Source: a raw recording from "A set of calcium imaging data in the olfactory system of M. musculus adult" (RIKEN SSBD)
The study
In vivo two-photon GCaMP imaging of the adult mouse olfactory system (sensory neurons, their axon terminals, mitral/tufted cells), comparing activity during nasal airflow and during odors at several dilutions.

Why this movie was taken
It is one trial of a concentration series with butyric acid and 'Hex' (hexanoic acid or hexanal). A living, tracheotomized mouse gets artificial sniffing, one cycle per 0.6 s (inferred); the odor here is butyric acid 1:2700 (inferred from the file label). GCaMP3 (brighter when calcium rises) is in mitral/tufted cells, inferred to be dendrites in glomeruli. Both panels show the same 497 x 24 µm strip, 0.66 µm per pixel. Top: gray fluorescence, fixed contrast. Bottom: dF/F against the mean of 48-53 s; black no change, red +30%, yellow +80%, white +150% or more, blue -25%, cyan -50%. There are 208 frames, 0.106 s apart, each the mean of 3 scans, covering 48.0-69.8 s of a 73 s recording. Stimulus times are not recorded; onset near 55 s is inferred from other sampled trials of the series. No motion or bleaching correction, so shifts of the tissue can also change dF/F. The recording was not selected and may be uneventful.

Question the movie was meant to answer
Does calcium along the strip change during this odor dilution, and if so where, when and in which direction?

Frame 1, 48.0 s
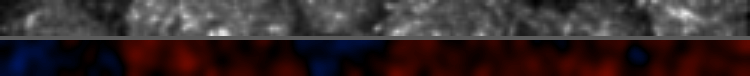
The strip most likely crosses a row of glomeruli in the olfactory bulb, where mitral and tufted cells spread GCaMP3-filled dendritic tufts. Six or so mottled, rounded domains separated by darker gaps fit neighbouring tufts, with the gaps probably unlabelled periglomerular cells and neuropil. From other work, each glomerulus collects sensory axons expressing one odorant receptor. Their glutamate depolarizes the tufts, calcium enters through glutamate receptors and voltage-gated channels, and local interneurons restrain the output or suppress neighbouring glomeruli. Airflow alone can drive some of these inputs, because many sensory neurons also respond to mechanical stimulation, to a degree that differs between glomeruli [PMC13116878], so artificial sniffing may keep the tufts rhythmically active without odor. The trial asks which glomeruli dilute butyric acid excites, which it inhibits, and which it leaves alone.

At this moment, before the inferred odor onset, the tufts are near their resting calcium. Several domains sit slightly above the baseline mean, while the domain at one end and a smaller one between two brighter neighbours sit slightly below it. Because these differences roughly follow glomerular borders, they may reflect separate ongoing or sniff-driven activity, but one frame cannot exclude a small tissue shift. The fine bright spots within domains are probably dendritic branches with more indicator, not active sites.

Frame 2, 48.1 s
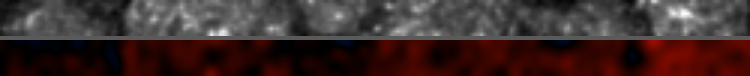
The tuft in the glomerulus at the far end, the one with the brightest dendritic branches, probably takes up a little calcium in this tenth of a second, well before the inferred odor onset. Its GCaMP3 signal rises from about 5% to about 12% above baseline, fairly evenly across the domain. The opposite end domain and the small middle one return from slightly below baseline to about baseline, while the large domain between them stays slightly raised. The two low domains were therefore not steadily suppressed.

Such unequal changes would fit airflow-driven input reaching glomeruli with different strength or timing within the 0.6 s sniff cycle. The even rise argues against a simple sideways shift, which would pair gains and losses along edges, but a small change in focal depth could mimic it. One step cannot separate these from frame-to-frame noise; recurrence at the sniff period would favour airflow, although breathing-linked motion could also repeat.

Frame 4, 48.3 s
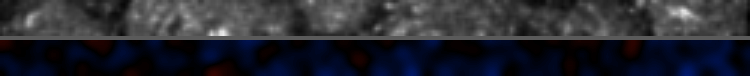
The tufts lose the small signal they had gained, as if input had paused between sniffs and pumps and exchangers were clearing the dendrites. Within about 0.2 s the far-end tuft, which had risen most, falls from about 12% above baseline to about 4% below it, with half of the drop done by 48.2 s. The other tufts fall less and lie only 1-3% below baseline, so no glomerulus stands out from its neighbours. Because the baseline averages over several sniffs, a trough below it need not mean inhibition.

This speed is possible for calcium: GCaMP3 releases it with a half-time near 0.13 s at body temperature [PMC4630588], so the indicator can follow part of a sniff-by-sniff change, though it blunts it. The fall crosses glomerular borders, as a shared sniff rhythm would, but a small depth change or overall brightness fluctuation could also dim everything at once. One rise and fall cannot establish a sniff rhythm.

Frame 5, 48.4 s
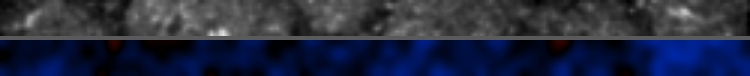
All the tufts keep losing signal and reach a low point together, so their calcium is probably at the trough between two sniffs. The far-end tuft falls furthest, from about 4% to about 11% below baseline, evenly and up to its border, while the others drop to about 4-7% below. This is the same tuft that rose most at 48.1 s, so it swings most widely in both directions, as expected if its sensory axons respond more strongly to airflow.

A shared timing with a different depth in each glomerulus fits one sniff rhythm driving inputs of unequal strength. A uniform brightness change would dim all tufts by the same fraction, so it cannot explain the difference, although local movement in depth still could. The 0.3 s from high to low is about half the inferred sniff cycle. If airflow drives these tufts, they should recover near 48.7 s; a dip below the multi-sniff mean still does not show inhibition.

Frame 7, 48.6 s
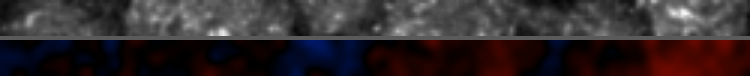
The tuft in the far-end glomerulus takes up calcium again, probably as the next artificial sniff drives its sensory axons. Its GCaMP3 starts recovering by 48.5 s, then climbs from about 6% below baseline to about 10% above it by 48.6 s, evenly up to its border. The large tuft between it and the middle one rises more weakly, to about 4%, while the small middle one is still about 3% below baseline and the opposite end is only just recovering.

The recovery comes close to the predicted time, and this mix of raised and lowered glomeruli resembles the one at 48.0 s, one inferred sniff earlier. That supports airflow input of different strength or timing in each glomerulus, and makes shared brightness flicker less likely. The mouse is tracheotomized, so its own breathing need not follow the nasal airflow. The dendrites hold their place sideways, but a small movement in depth could still contribute. A single repeat is suggestive, not proof, and precedes the inferred odor onset.

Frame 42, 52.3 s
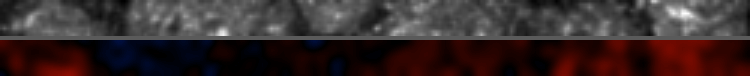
The tufts are still in the same pre-odor state: calcium probably rises and falls with each artificial sniff, with no lasting gain or loss since 48.6 s. Every tuft cycles with a period of 0.6 s, so the rhythm no longer rests on a single repeat. The far-end tuft still swings most, from about 11% above baseline at 51.7 s to about 12% below at 52.0 s, then back to about 9% above by 52.2 s. Strong airflow-sensitive input to that glomerulus would explain it.

The large tuft between it and the middle one swings about half as far, and the middle and opposite-end tufts about a third as far. These last two also tend to peak slightly later, by roughly 0.05 s, which is why they can look low while the far-end tuft is already high. Unequal strength and timing fit separate sensory inputs better than one movement of the whole tissue, though rhythmic depth movement may still add to the swing. Any odor response must exceed this cycle or outlast it.

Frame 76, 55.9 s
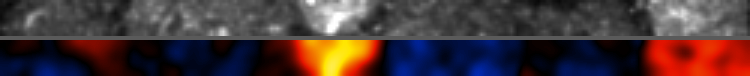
Two glomeruli are now strongly excited, so dilute butyric acid has probably reached their sensory axons and their mitral and tufted dendrites are loading with calcium. The far-end tuft goes first: its GCaMP3 starts up by 55.0 s, reaches about 40% above baseline at 55.1 s and 50-55% by 55.5 s, then slips to about 28% by 55.9 s. The small middle tuft follows 0.1-0.2 s later, reaching about 37% at 55.3 s. It sags to about 20%, then surges to about 55% at 55.8-55.9 s, with some 90% along one strand of dendrites. Odor latencies that differ between glomeruli over about 0.15 s are known in this layer [PMC6397951]. Both responses far exceed the airflow swing and stop at glomerular borders, which motion would hardly produce.

The middle tuft's surge suggests fresh odor input with the next sniff. The far-end tuft shows no such second surge and is already declining, which could be adaptation, conduction failure in overdriven axons or feedback inhibition.

The large tuft between them is inhibited at the same time. It misses its sniff peak due near 55.3 s, stays about 5-11% below baseline, and its swing shrinks to less than half. The other tufts dip more weakly. This starts too abruptly for bleaching or slow focus drift, so lateral inhibition by the excited glomeruli is likely, although the odor could also suppress these tufts' own sensory input.

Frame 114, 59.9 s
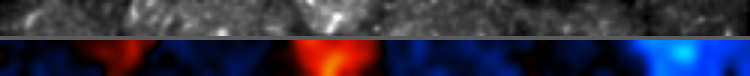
The far-end glomerulus has reversed from excitation to deep suppression: its mitral and tufted dendrites now hold less calcium than in any pre-odor trough. Their GCaMP3 falls through baseline at about 56.4 s, reaches 20% below by 57.0 s, and settles near 27% below from 58 s, about 45% in the core where the branches were brightest. Its airflow swing is gone, shrinking from some 23 points to about two. Tissue movement would still modulate what light remains, so the earlier swing there was mostly calcium. One bright process inside the domain stays only 5-10% below baseline and the neighbouring tuft keeps its pattern, so defocus or bleaching is unlikely. The tuft has probably lost its ongoing airflow drive, because its sensory axons adapted or fell silent, because interneurons now restrain it, or both. Suppression of this kind in mitral and tufted tufts usually reads as a loss of ongoing firing [PMC8578712].

The middle tuft remains excited and sniff-coupled, cycling between about 20% and 45-50% above baseline, so airflow and probably odor still reach the nose. The large tuft beside it remains inhibited, but the hold is loosening: its sniff peaks rise from about 8% below baseline to just under it. The tuft next to the far end regains its airflow swing from 57 s. A narrow border zone between the two tufts at the opposite end has climbed slowly since about 57.5 s to 12-18%, without the sharp sniff steps of the middle tuft.

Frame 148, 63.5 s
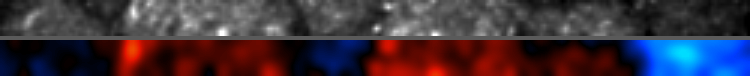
The odor drive has probably ended, because several glomeruli switch state within the same sniff. The middle tuft still peaks at about 44% at 60.6 s, reaches only about 20% at 61.3 s, and is back at baseline by 61.7 s. The large tufts on both sides of it jump the other way in that same sniff, from peaks near or just under baseline to about 10-13% above it. Adaptation of the middle tuft's axons alone would not release its neighbours so sharply, whereas odor removal would stop the excitation and the inhibition together, about 6 s after they began.

The large tufts then overshoot. The one on the far-end side climbs sniff by sniff to 27% at 63.1 s with a swing wider than before the odor, and the other reaches about 17%; the tuft next to the far end also rises to about 16%. Rebound after inhibition would fit, as would a late input from lingering odor. A focus shift is a poor explanation for a change that starts within one sniff. The middle tuft is back to its weak cycle, within about 5% of baseline.

The far-end tuft sinks slightly further, to about 33% below baseline with no sniff swing, so its suppression outlasts the odor response. The bright process inside it fades between 60 and 61.5 s, as if it too had been held active by the odor.

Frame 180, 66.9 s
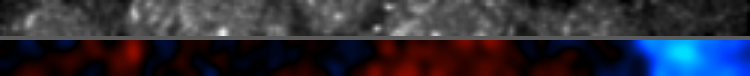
Most of the strip is returning to sniff-driven cycling around its pre-odor level, while the far-end glomerulus remains silenced. The two large tufts have lost much of their late calcium gain: their GCaMP3 signal now falls to about baseline or slightly below between sniffs, instead of staying raised. In the one between the middle and far-end tufts, sniff peaks shrink from about 30% at 63.7 s to about 19% by 66.6 s, while in the other they shrink from about 15% to 7%. A fading rebound or a slowly clearing input would fit. The middle tuft cycles within about 6% of baseline, so it shows neither lasting excitation nor suppression.

The far-end dendrites stay about 33% below baseline, 45% or more in the core, and their level moves by only about one point through each sniff. Because airflow still drives their neighbours, the block is local: sensory axons that respond to both airflow and odor may remain silent after strong activation, or interneurons may hold this glomerulus down. Movement of this tuft out of focus is unlikely, since the adjoining tuft keeps its dendritic pattern and the same silence follows butyric acid at other dilutions in this strip.

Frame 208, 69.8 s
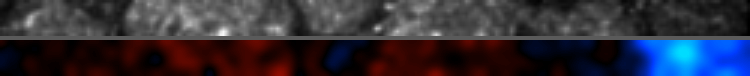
The far-end glomerulus is still silenced as the movie ends. Its mitral and tufted dendrites stay about 33% below baseline with no sniff swing, some 13 s after they fell through baseline and more than 8 s after the middle tuft stopped responding. Neighbouring tufts keep cycling, so the loss is not a general failure of airflow. Silent sensory axons or lasting local inhibition both fit.

The large tuft on the far-end side keeps losing its overshoot: its sniff peaks shrink from about 21% at 67.3 s to 14% at 69.7 s, with troughs back at baseline, so it has nearly returned to its pre-odor cycle. The other large tuft does not fade steadily, peaking between 8% and 14%, and the opposite-end tuft peaks at about 5-7%, usually slightly behind the rest, as before the odor. Different airflow timing in each glomerulus would explain that lag. The middle tuft stays near baseline, within about 5%.

Overall, calcium changed glomerulus by glomerulus: the middle tuft was excited for as long as the odor seemed to last, the far-end tuft was excited and then silenced, and the large tufts were inhibited first and raised afterward.

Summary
Mitral and tufted dendrites in each glomerulus probably report input from axons sharing one odorant receptor, shaped by local interneurons. From 48 to about 55 s, their calcium cycled weakly at the 0.6 s sniff period. The far-end tuft swung most (about ±11%), suggesting strong airflow input.

At about 55.0 s the far-end tuft was abruptly excited, and the middle tuft followed 0.1-0.2 s later. The middle tuft stayed excited for ten sniffs, peaking with each at about 44-55% after the first (75-90% along its brightest strand), so it probably received fresh odor input each cycle. The far-end tuft peaked once, at about 54%, fell through baseline at 56.4 s, settled 27% and later 33% below it with no sniff swing, and stayed there to 69.8 s. The large tuft between them dropped below baseline with the onset and its swing shrank; the other tufts dipped more weakly. In the sniff at about 61.2 s the middle tuft's response collapsed and both large tufts jumped above baseline, so the odor probably ended then. Their overshoot reached about 30% and 17% and mostly faded.

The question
Yes: calcium changes, and the direction depends on the glomerulus. The middle tuft is excited from about 55.2 to 61.5 s. The far-end tuft is excited from 55.0 to 56.4 s, then suppressed through 69.8 s. The large tuft between them is inhibited from about 55.1 to 61 s, then raised, with peaks of 19-30% from 61.9 s that decline to 14% by the end.

The movie answers this well for place, time and direction. Stimulus times are not recorded, but the onset and offset are sharp and shared across glomeruli. The same strip gave the same middle and far-end responses, at almost the same size, to butyric acid at 1:300 and 1:8100. With Hex, the far-end tuft instead followed each sniff and the middle one was not excited. This ties the pattern to the odor and makes drift or defocus unlikely. It also suggests that these two responses are near saturation across the three dilutions. The percentages are lower limits, because detector offset was not subtracted.

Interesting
1. The far-end tuft, most airflow-driven beforehand, loses its sniff swing for about 13 s, more than eight beyond the apparent odor end. Its sensory axons may fall silent after strong activation (depolarization block or adaptation), or inhibition may persist. Habituation after prolonged odor has been traced to the sensory neurons in other work [PMC4585128]. The loss is clear; its cause is uncertain. Imaging axon terminals alongside dendrites, with local GABA-receptor blockers, would separate axonal silence from inhibition.

2. One bright process inside the silenced tuft stays near its baseline signal during the odor and fades only at 60-61.5 s, and it does so at all three dilutions. It may belong to a cell with input from another glomerulus, or escape the local block. Confidence is moderate that it is odor-driven and low about its identity; tracing it to its cell body would test this.

3. The large tufts are inhibited during the odor and overshoot within one sniff of its apparent end. Lateral inhibition followed by rebound fits. In other work, strong lateral inhibition comes from only a few surrounding glomeruli [PMC6367436], which may be why the tufts differ. Direct odor suppression of their own sensory axons is an alternative. The timing is clear and the mechanism is not; imaging their sensory axons while varying odor duration would decide.

